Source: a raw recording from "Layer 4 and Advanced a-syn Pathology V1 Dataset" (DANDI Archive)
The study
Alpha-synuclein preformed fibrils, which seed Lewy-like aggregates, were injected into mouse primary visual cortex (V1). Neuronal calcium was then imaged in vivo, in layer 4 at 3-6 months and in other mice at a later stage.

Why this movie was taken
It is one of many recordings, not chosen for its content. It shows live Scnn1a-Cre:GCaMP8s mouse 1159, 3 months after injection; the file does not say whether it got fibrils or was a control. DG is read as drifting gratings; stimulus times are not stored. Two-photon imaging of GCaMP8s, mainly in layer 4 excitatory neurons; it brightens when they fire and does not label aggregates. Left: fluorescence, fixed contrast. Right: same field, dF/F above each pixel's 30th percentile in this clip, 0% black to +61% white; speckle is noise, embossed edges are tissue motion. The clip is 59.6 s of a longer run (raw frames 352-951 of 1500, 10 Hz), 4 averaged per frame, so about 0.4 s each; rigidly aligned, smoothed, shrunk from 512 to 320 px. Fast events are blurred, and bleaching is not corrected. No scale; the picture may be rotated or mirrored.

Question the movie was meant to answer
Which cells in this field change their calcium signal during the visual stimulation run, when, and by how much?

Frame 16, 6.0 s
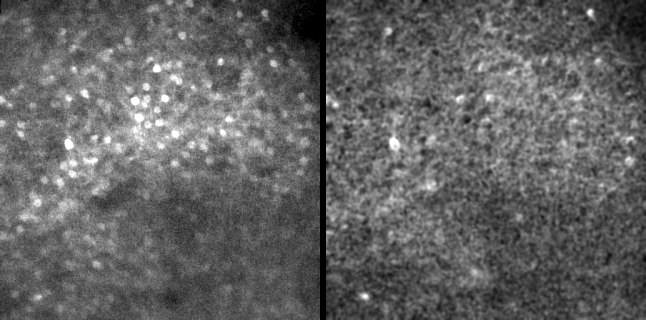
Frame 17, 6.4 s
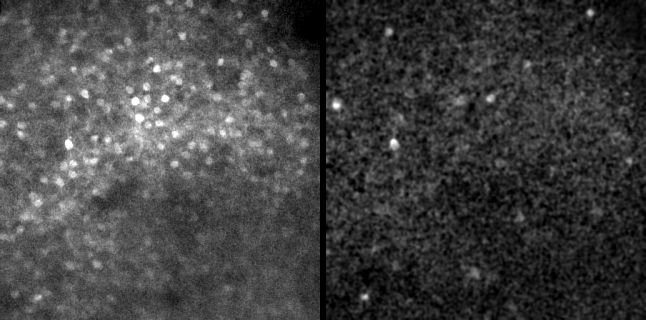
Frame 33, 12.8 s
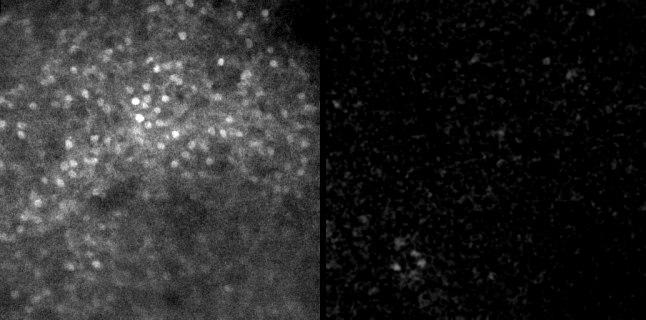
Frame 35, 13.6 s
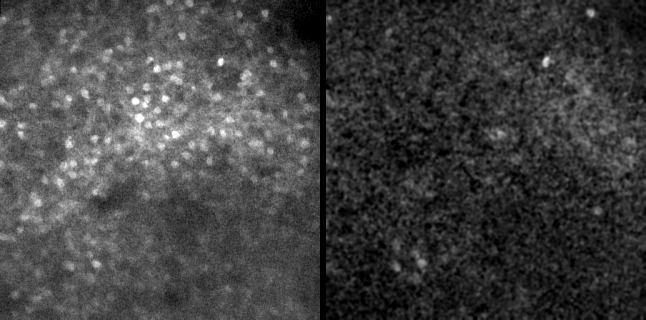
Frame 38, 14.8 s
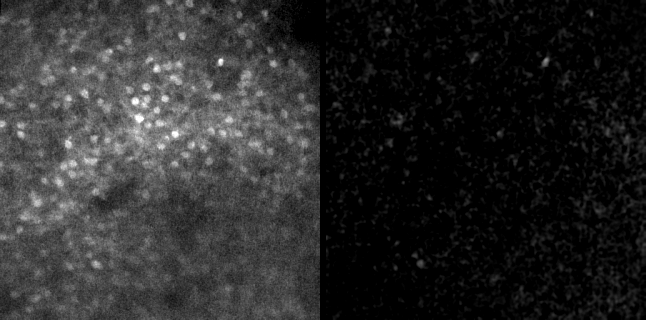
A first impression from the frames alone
Broad pulses seem to come in two kinds: somata scale with the neuropil in some and lag far behind it in others. Frames: the 6.0 s pulse is among the largest (neuropil near +30%), yet the ratio view shows few dark spots over band somata. The 38.0 s pulse is about half that size and is riddled with dark spots, as are those at 18.4, 28.0 and 33.6 s. The 44.0 s pulse, similar in size to 38.0 s, again shows weaker spots in the middle of the band. Established: adding the same light to soma and surround makes a brighter soma look darker in dF/F. Inference: spot depth should follow neuropil amplitude if somata were always silent, and it does not. Many somata may be weakly recruited together at 6.0 and 44.0 s, while the other pulses are mainly neuritic. Bleaching could fill in early spots, but the 38.0 versus 44.0 s difference does not follow a steady trend. Small focus or lateral shifts remain possible.

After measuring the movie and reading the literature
Motion blur deepens some dark cell spots
In some broad brightening waves nerve cell bodies look darker than their surroundings, and the darkest cases mostly come with image blur from tissue movement, with no sign of two separate kinds of wave.

True focus shift, behaviour, a calcium-independent channel and the raw 10 Hz run could not be examined. Movement as the cause is therefore inferred from blur in the images.

Layer 4 of this mouse's visual cortex brightens in repeated broad pulses. The first reader saw cell bodies stand out as dark spots in some pulses and not others, and proposed two kinds: one recruiting many somata weakly, one mainly neuritic.

The difference in appearance is real. Across 300 somata, the soma rise per unit of surrounding rise is 0.88 [0.82-0.93] at 38.0 s but 1.05 at 6.0 and 44.0 s. The grouping fails: two of the four "dark" pulses, 18.4 and 28.0 s, have slopes of 1.05 and 1.09. The 43 pulse frames form one continuous spread, and a single component is preferred.

The darkest frames are blurred. All 6 main-movie frames with slope below 0.95 exceed the blur threshold, as do 21 of 25 across six movies, against 41 of 268 other pulse frames. Silent somata can mimic blur: with textured neuropil a simulation gives 0.16. Away from somata that simulation gives negative blur, whereas 38.0 s measures 0.38 there and 44.0 s 0.11. Blur in one set of tiles predicts lost soma contrast in the other (R2 0.01 to 0.37), and the effect holds by event (18 events, p 0.006). With blur removed, 38.0 and 44.0 s have the same soma-to-neuropil gain, 0.44.

Several measurements go against a pure blur account. In the main movie 19 of 37 other pulse frames are also above threshold, and frame 71 is blurred with slope 1.09. The 18.4 s spots occur with little blur. Frame 85's blur is barely directional, so focus shift remains possible. A 20-peak regression was not significant (p 0.18). Without the four most blurred frames R2 with blur is only 0.25. About half the variance is unexplained, and corrected gain drifts down with time.

The processing matters: frames are 4-frame averages, alignment leaves sub-pixel shifts, and bleaching over a fixed baseline fills in early spots at 6.0 s.

The five other recordings, from this and three other mice, show the same dependence on blur. Treatments are unknown, so nothing can be tied to fibrils. That V1 neuropil is more reliable than nearby somata, with a state-dependent ratio, is published (PMC5519560), as are movement artefacts in awake V1 (PMC7318612). The record is silent. The two-kinds reading is not supported; its key contrast is most likely a motion artefact, about 0.65.

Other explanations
1. Weak joint recruitment of somata at 6.0 and 44.0 s only: about 0.1. For: excess rises about +0.05 in both, in odd and even cells; blur-corrected gain at 6.0 s is 0.62, at 38.0 s 0.44. Against: 18.4 and 28.4 s rise as much (+0.047, +0.064), 44.0 s equals 38.0 s after correction (0.44), 33.6 s (called dark) is 0.60, slopes unimodal.
2. Axial focus shift as the main cause: about 0.15. For: frame 85's blur is nearly isotropic, and an isotropic blur simulation fits it; frame 56 and 133-135 leave residuals. Against: directional blur at 48, 84, 96. No z reference, untested.
3. Bleaching with a fixed baseline: a contributor at 6.0 s; cannot explain 38.0 versus 44.0 s.
4. Slow change of soma-neuropil coupling: blur-corrected gain falls with time (r -0.50); unexplained, drift or bleaching equally possible.
5. Ordinary neuropil amplitude: dark spots at 18.4 and 28.0 s fit a large pulse over partly responding somata (depth residuals 0.06 and -0.13).
6. Noise: rejected for 38.0 versus 44.0 s, confidence intervals do not overlap.

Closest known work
PMC5519560 (passages opened), nearest for the biology: in mouse V1 layer 2/3 neuropil responds to gratings more reliably than nearby somata, is coherent to at least 200 um, and the cell-to-neuropil ratio changes with brain state and contrast. Same: broad neuropil signals with weaker somata. Differs: layer 2/3, OGB/GCaMP6s, compared across conditions, not successive pulses.
PMC7318612 (passages opened), nearest for the artefact: movement in awake V1 two-photon imaging changes apparent activity and its correlation with running. Differs: boutons and z-motion measured with dye-filled vessels; it says somata change relatively little with a few microns of z-shift.
PMC8643497 (abstract only): cortical dysfunction after striatal alpha-synuclein seeding.
Left as new: nothing established, only a per-movie measure of how blur changes the soma-to-neuropil appearance.

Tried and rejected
- Excess after pixel-shift registration: interpolation-sensitive, replaced by spline alignment and a template-derivative fit.
- Border fill to recover integer shifts: none visible.
- Ring/far-annulus test: ring followed amplitude (r -0.79) more than blur (r -0.50), so it did not support blur specifically.
- Running-median baseline: unreliable at clip ends and in dense pulses.
- Peak-only regression, 20 frames, frame 96 left out: p 0.18.
- First silent-soma simulations gave blur of at most 0.07, but textured neuropil gave 0.16, so all-pixel blur is not decisive; non-soma blur was used instead.
- Two-component mixture: not favoured in the main movie; mildly favoured in 4 of 5 others, perhaps a blur tail (inference).
- Processing: 4-frame averaging, alignment residuals up to about 0.5 px, smoothing and a fixed 30th-percentile baseline can create or hide dark spots; the raw 10 Hz data could not be checked.

